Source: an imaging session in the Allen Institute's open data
# Inhibitory cells that burst between the flashes: mouse visual cortex early in training

A mouse watches a grating flash on and off, waiting for it to turn. Just below the surface of its primary visual cortex, a group of 23 inhibitory neurons tends to switch on in the grey gaps between flashes. About 300 ms after the grating disappears, they sometimes burst together. They do so most when the mouse sits still, and two and a half times as often after vertical bars as after horizontal ones.

Mixed among them is a second, less sharply bounded group with different habits. These cells hardly follow the flashes, rise steeply when the mouse moves, and stay elevated while one particular horizontal grating is being repeated. Roughly a third of the superficial inhibitory cells in this animal therefore fall into two teams, each with a shared visual preference and its own relation to behavioural state.

## The circuit and the experiment

Cortical inhibition comes from several families of cells. Parvalbumin (PV) cells inhibit the cell bodies of excitatory neurons, and somatostatin (SST) cells inhibit their dendrites. VIP cells, concentrated in the upper layers, mainly inhibit SST cells and are inhibited by them in turn. Layer 1 holds further types, including neurogliaform cells. In this mouse all the families carried the calcium indicator jGCaMP8s, and nothing in the recording tells them apart. Every family name given to a recorded cell below is a guess.

The session followed 292 inhibitory cells for an hour, at eight depths from 40 to 312 µm beneath one 400 µm square of cortex, about 11 times per second. "Deep" here means 248 to 312 µm, near the top of layer 4. Activity is given in standard deviations (SD) of each cell's own signal.

The mouse, a four-month-old male, was at an early stage of learning to detect changes. A grating appeared for 250 ms, followed by 500 ms of grey. After a run of repeats lasting typically 19 s, it turned by a right angle, and a prompt lick earned water. Licking too early postponed the change. There were four gratings: 0° and 180°, called vertical here by the usual convention, and 90° and 270°, called horizontal.

The mouse caught 121 of 154 changes (79%), with a median delay of 0.41 s. It was also impatient, licking at 22% of comparably timed repeats. It sat still for 53% of the hour, fidgeted on its wheel for 27% and ran for 20%. No pupil or eye record was available, so the wheel is the only independent sign of arousal.

## 1. A superficial team bursts in the grey gap

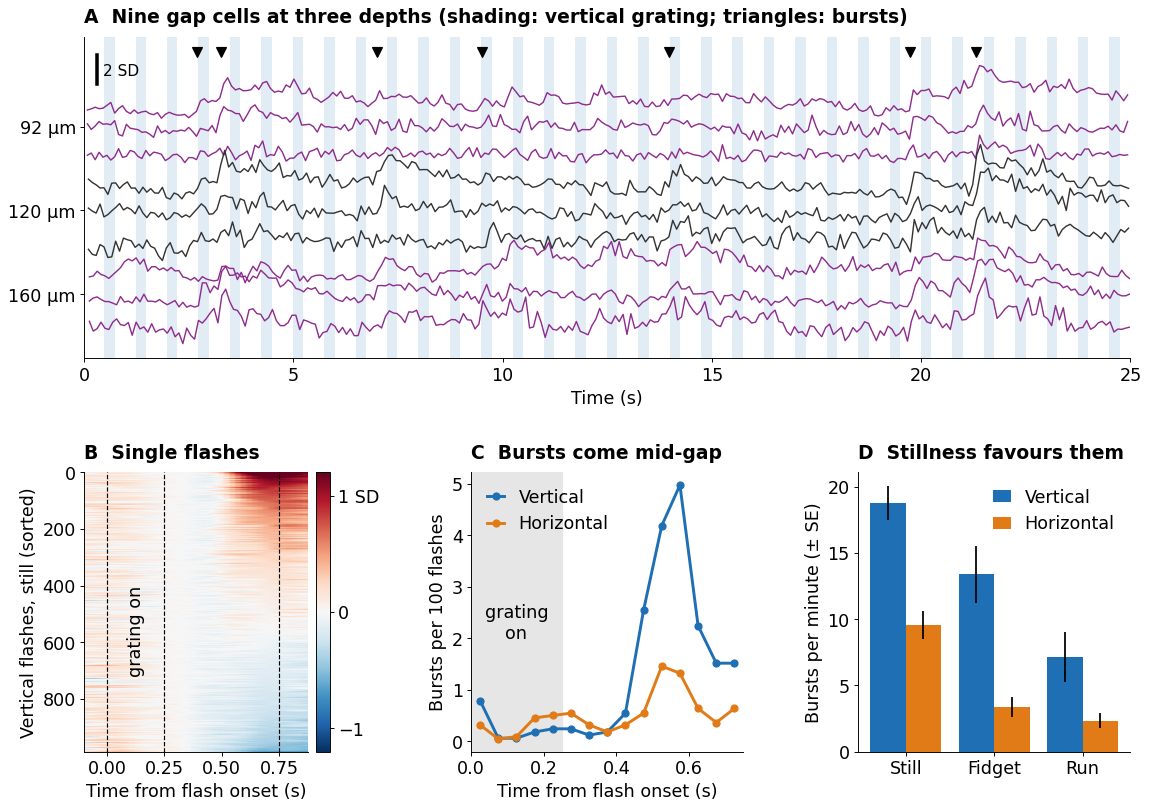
The 23 "gap cells" stand out because their moment-to-moment fluctuations are shared. With the average visual response set aside, pairs of them correlated at 0.34, against 0.13 with other cells. The bond was nearly as strong between cells more than 200 µm apart (0.30). The first half hour alone identified 21 of the 23, and that grouping held in the second half. Two lay at 40 µm and the rest at 92 to 160 µm, where they made up 18% of the inhibitory cells. None lay deeper.

The team produced 610 bursts, meaning rises of its average calcium signal by at least 0.5 SD within 0.2 s (panel A). Sliding the cells' records against each other in time left at most four. During established runs of repeats, 65% of bursts began 200 to 400 ms after the grating vanished, a window covering only 27% of the cycle. Just 11% began while the grating was on (panel C).

Most gaps passed without one. Even in the best conditions, with vertical bars and a still mouse, only 21% held a burst, and in the remainder the team's signal did not rise on average (panel B). What looks like a gentle climb before each flash in the average is built from occasional collective events of varying size.

The bursts belong to the cells. The rise in their cell bodies was ten times that in the surrounding mesh of fibres. A typical member rose by 0.6 SD when its partners at other depths burst, whereas non-members at the same depths rose by about 0.1 SD. A separate group of 18 cells, mostly in layer 1, joined in partly (0.4 SD), and deep cells did so weakly (0.2 SD). Licks were no more common around bursts than at other times (45% against 49%).

In mice fully trained on this task, VIP cells are suppressed by familiar pictures and ramp up between them (Garrett et al., 2020, eLife). High-contrast gratings also suppress many VIP cells (Millman et al., 2020, eLife). The gap cells fit that description in depth and timing, and 18 of the 23 declined during flashes, although gratings also suppress the rarer Sncg family of presumed cholecystokinin cells (Bugeon et al., 2022, Nature). If the gap cells are VIP cells, activity between stimuli is already present at the grating stage of training. Their synchrony could come from a common input or from coupling among themselves.

## 2. The bursts depend on which grating is being shown, and on stillness

The screen is the same grey in every gap, yet the team burst 15.5 times per minute between vertical gratings and 6.2 times per minute between horizontal ones (p < 0.001, shuffling whole runs). The preference was almost unanimous. After allowing for movement and licking, 22 of the 23 cells were more active during vertical runs, 15 of them significantly, and none significantly favoured horizontal. The bias weakened over the hour, from 17.0 against 4.6 bursts per minute in the first half to 14.2 against 7.9 in the second.

Movement discouraged bursts, even though it slightly raised the team's average level. Their rate fell from 14 per minute in stillness to 7 during fidgeting and 4 during running, and the vertical preference held in each state (panel D). Drinking made little difference to them.

The bursts could be a prediction of the next flash or a rebound from the last one. Their timing leans towards a rebound, because the chance of a burst peaked in mid-gap and fell as the next flash approached. They also needed almost no build-up, reaching their full rate by the second flash of a vertical run. But neither this nor their dependence on orientation settles the matter, since the rhythm never varied and the next grating was nearly always the same as the last.

The simplest rebound, in which stronger inhibition produces a stronger release, fits poorly. Vertical gratings drove the inhibitory population less than horizontal ones did, and the team's dip was no deeper before a burst than before an empty gap. What did precede bursts was slightly lower activity in the deep cells (by 0.07 SD). A reasonable guess is that a resting cortex falls briefly quiet after the stimulus and then restarts, and that the gap cells are especially sensitive to the restart. No flashes were omitted in this session, so the direct test of prediction is missing.

## 3. Vigorous fidgeting recruits inhibitory cells much as running does

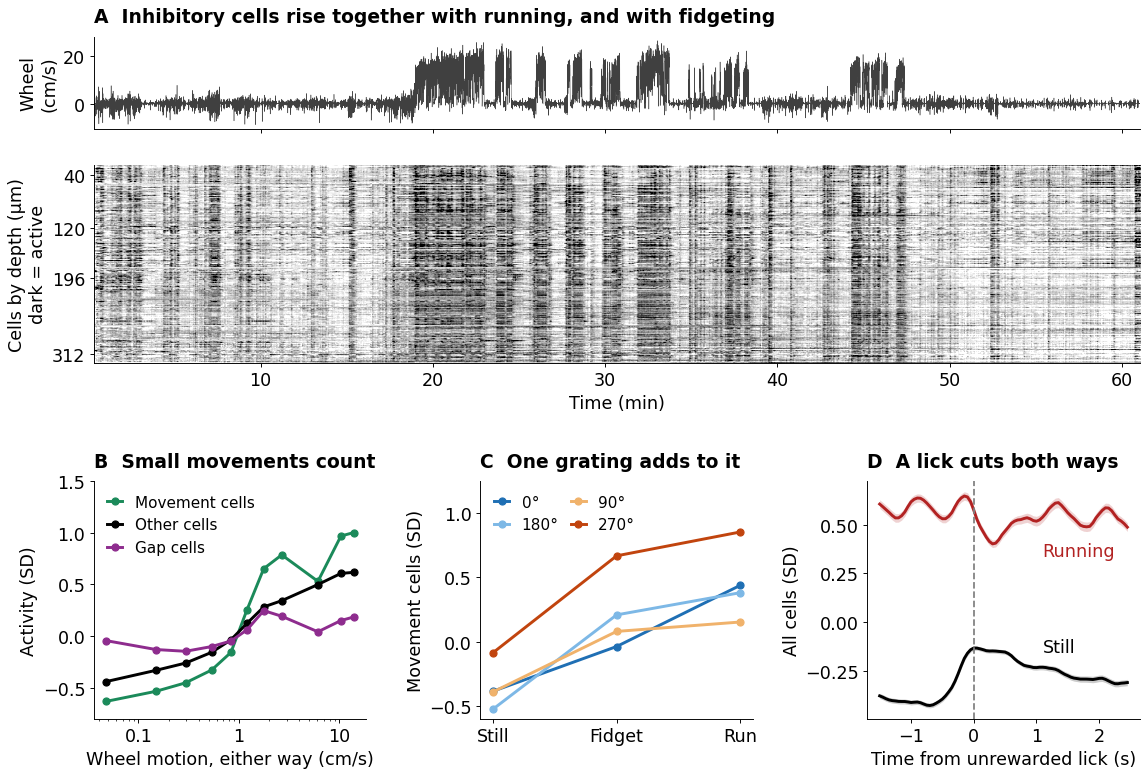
Running raised activity in 237 cells (81%) and lowered it in 9, with a mean rise of 0.87 SD and an increase at every depth (panel A). It also tripled the flash response of the cells that flashes excited. That much is expected, since locomotion recruits VIP, SST and PV cells alike during visual stimulation (Pakan et al., 2016, eLife).

Travel was not required. This mouse did not run for the first 19 minutes, but it often rocked the wheel back and forth. Fidgeting as a whole produced just under half the rise seen when running at 11 cm/s. The most vigorous fidgeting, with about 2 cm/s of motion and no forward progress, filled only 3% of the hour but produced 71% of that rise. Once the mouse was running, speed mattered little (correlation 0.16). Panel B shows how early the climb begins. Most of the running effect survived subtracting all the surrounding fluorescence, and it was unchanged in the cells least affected by drift of the tissue.

Licks worked in either direction (panel D). When a still mouse made an unrewarded lick, the population rose by 0.25 SD, starting about half a second before the tongue arrived, at about the time the wheel began to stir. When a running mouse licked, it braked, and the population fell by 0.11 SD. The tongue itself contributed little. About two seconds into drinking, at nearly six licks per second, activity was the same as it was after a fruitless lick.

These cells therefore seem to follow how active the animal is overall, more than any particular movement. A widespread arousal input, such as acetylcholine or noradrenaline, is a likely cause, though neither was measured and the wheel cannot separate arousal from movement itself.

## 4. A second team holds one grating as a steady level

Thirty "movement cells", 28 of them at 92 to 196 µm, formed another correlated group. They correlated at 0.32 among themselves and at 0.17 with the gap cells beside them, although the edges of this group were less sharp. Running raised them by 1.36 SD, compared with 0.24 SD for the gap cells.

Judged by single flashes they would seem almost blind, with an average response of −0.02 SD even to the grating they favoured. Yet after allowing for behaviour, their sustained level was 0.50 SD higher during runs of the 270° grating than during runs of the 90° grating, which has the same orientation. All 30 leaned the same way, 27 significantly, and about two dozen cells outside the group leaned as strongly as a typical member. The preference appeared in both halves of the session and in all three behavioural states, and it was about twice as large when the mouse moved (panel C). It took 5 to 10 s to develop after a change, a delay that may partly reflect the pause for drinking and the slowness of calcium signals.

The 270° grating might simply have aroused the mouse, and the bulk of the other cells did rise a little with it (0.13 SD). But wheel movement did not differ detectably among the gratings, and 0.36 SD of the preference remained after allowing for the activity of deep cells as a stand-in for arousal.

These cells probably receive a shared visual input whose effect a strong arousal input amplifies. Their depth and sensitivity to running also suggest VIP cells, in which case the two teams could be subdivisions of one family. There is a partial precedent: most VIP cells are more active during running, but one type, thought to lie in layer 1, prefers rest (Bugeon et al., 2022, Nature). The gap cells lay mostly deeper, however, and only their bursts favoured rest.

## 5. The cells tell the horizontal gratings apart, but barely the vertical ones

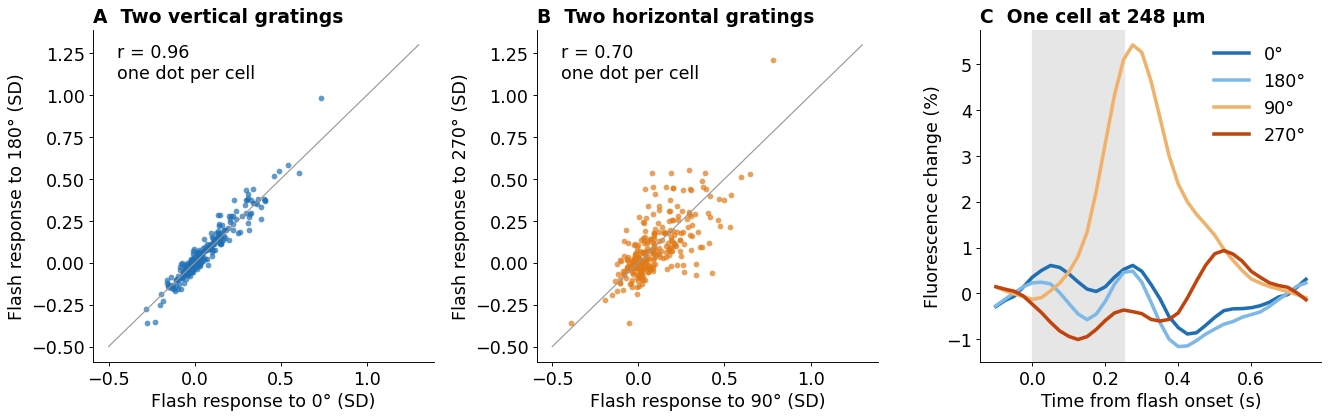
Turning a stationary grating by 180° keeps its orientation and can only alter where the light and dark bars fall. Inhibitory cells pool input from many neighbours, so they might be expected to ignore this. For the vertical pair their flash responses did. Responses to 0° and 180° correlated at 0.96 across cells, and no cell distinguished them significantly (panel A).

For the horizontal pair, 137 cells (47%) responded differently, with 74 favouring 90° and 63 favouring 270° (panel B). That is more than the 120 cells that distinguished vertical from horizontal. One cell at 248 µm answered the 90° grating and almost nothing else (panel C). From the response to a single flash, in runs not used for fitting, the population identified which horizontal grating was shown 90% of the time. For the vertical pair it scored 50%, which is chance. The vertical pair was not wholly confused, because sustained activity levels separated it 71% of the time. The gap cells, for instance, sat 0.3 SD higher with 180° than with 0°, though they burst equally often.

The nearly even split of preferences argues against one horizontal grating simply being stronger. More probably, many of these cells inherit a sensitivity to bar position from their inputs. Why mainly for horizontal bars? The pictures themselves were not available, so the plainest possibility stays open: the turn may have shifted the vertical bars much less than the horizontal ones. Head-fixed mice also move their eyes mainly sideways (Zahler et al., 2021, eLife), which would shift vertical bars across the retina and leave horizontal ones in place. This too is a guess. It predicts that vertical runs close together in time should reveal a passing sensitivity to bar position, and the trend was not significant (p = 0.08).

## 6. Flashes excite deep cells and divide superficial ones

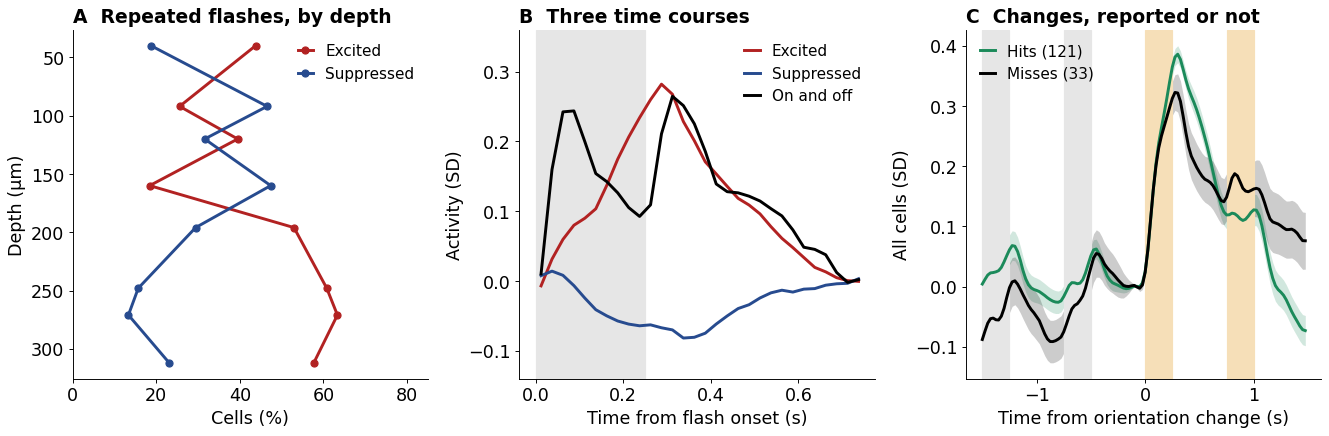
Repeated flashes excited 130 cells (45%) and suppressed 84 (29%), relative to the preceding grey. The balance depended on depth (panel A). At 248 to 312 µm, 61% were excited and 17% suppressed. At 92 to 160 µm, 28% were excited and 42% suppressed, with the gap cells accounting for the excess of suppression. The layer 1 cells at 40 µm leaned towards excitation again. The contrast between upper and deeper cells persisted in the still mouse. It probably reflects more PV and SST cells near layer 4, where thalamic input arrives, and more VIP cells above.

Most excited cells climbed throughout the flash and peaked just after it ended. Eighteen cells instead marked both its edges, with one sharp peak about 90 ms after onset and an equally high one about 60 ms after offset, both times uncertain by a few tens of milliseconds (panel B). Eight of them lay at 196 µm. Such speed suggests PV cells. The end of a grating is thus followed by two separate waves of inhibitory activity, a prompt one in these cells and a late, unreliable one in the gap team.

A few individuals broke the pattern. One cell at 271 µm responded to flashes nearly twice as strongly as any other. One at 312 µm was pushed down by all four gratings, even when they were new. One at 92 µm inverted the usual rules: it followed flashes well, but it was quieter during running and responded less to a change than to a repeat.

## 7. A change reaches the inhibitory cells even when the mouse misses it

A new orientation largely overrode these divisions. Between 100 and 300 ms after onset, ahead of the typical lick, the mean response was 0.30 SD, five times the response to the preceding repeat. It was significantly larger in 217 cells (74%) and smaller in only 2. Of the 84 cells that repeats suppressed, 68 now rose. The likely cause is that a new orientation engages excitatory inputs that have not adapted, and that these feed nearly every kind of inhibitory cell.

The rise above the preceding grey was 0.31 SD on hits and 0.27 SD on misses, a difference within chance (p = 0.18), and the two parted mainly around the time of the lick (panel C). Repeats that drew a mistaken lick gave only 0.13 SD. The population pattern separated changes from repeats with 90% accuracy on held-out trials, and it flagged 28 of the 33 changes that the mouse missed.

What did differ was the level from which the response started. The mouse missed 16 of the 39 changes that arrived when inhibitory activity was highest and 10 of the 39 when it was lowest, but only 7 of the 76 in between. For the first 48 minutes, misses came almost only while it was moving, with the population nearly 0.5 SD higher than before hits. Later misses came mostly when the cells were very quiet. The change thus reached this circuit on most misses, and the animal's state, too roused early and perhaps disengaged late, may have decided whether it was acted on.

Sensory strength may also matter somewhat. Changes to horizontal evoked more activity than changes to vertical (0.34 against 0.27 SD), and the mouse caught more of them (88% against 69%, p = 0.005).

When the flashes finally stopped, the population stood 0.86 SD above its recent level for the remaining 20 s. This looks like release from suppression, but the surge began about a second before the last flash ended, alongside a bout of fidgeting. It happened only once and cannot be credited to the end of the stimulus.

## What this session leaves open

In this mouse, inhibitory cells acted largely as one population when the animal stirred or the grating changed. Their differences emerged in the monotonous stretches between changes, when some neighbouring superficial cells split into a team that burst mostly after vertical bars and a team that rose with movement and one horizontal grating. If both inhibit other inhibitory cells, they would relieve excitatory neurons at different moments, one in brief pulses during rest and the other steadily during activity. One session cannot show whether training created these teams, or whether another patch of cortex would favour the same gratings.

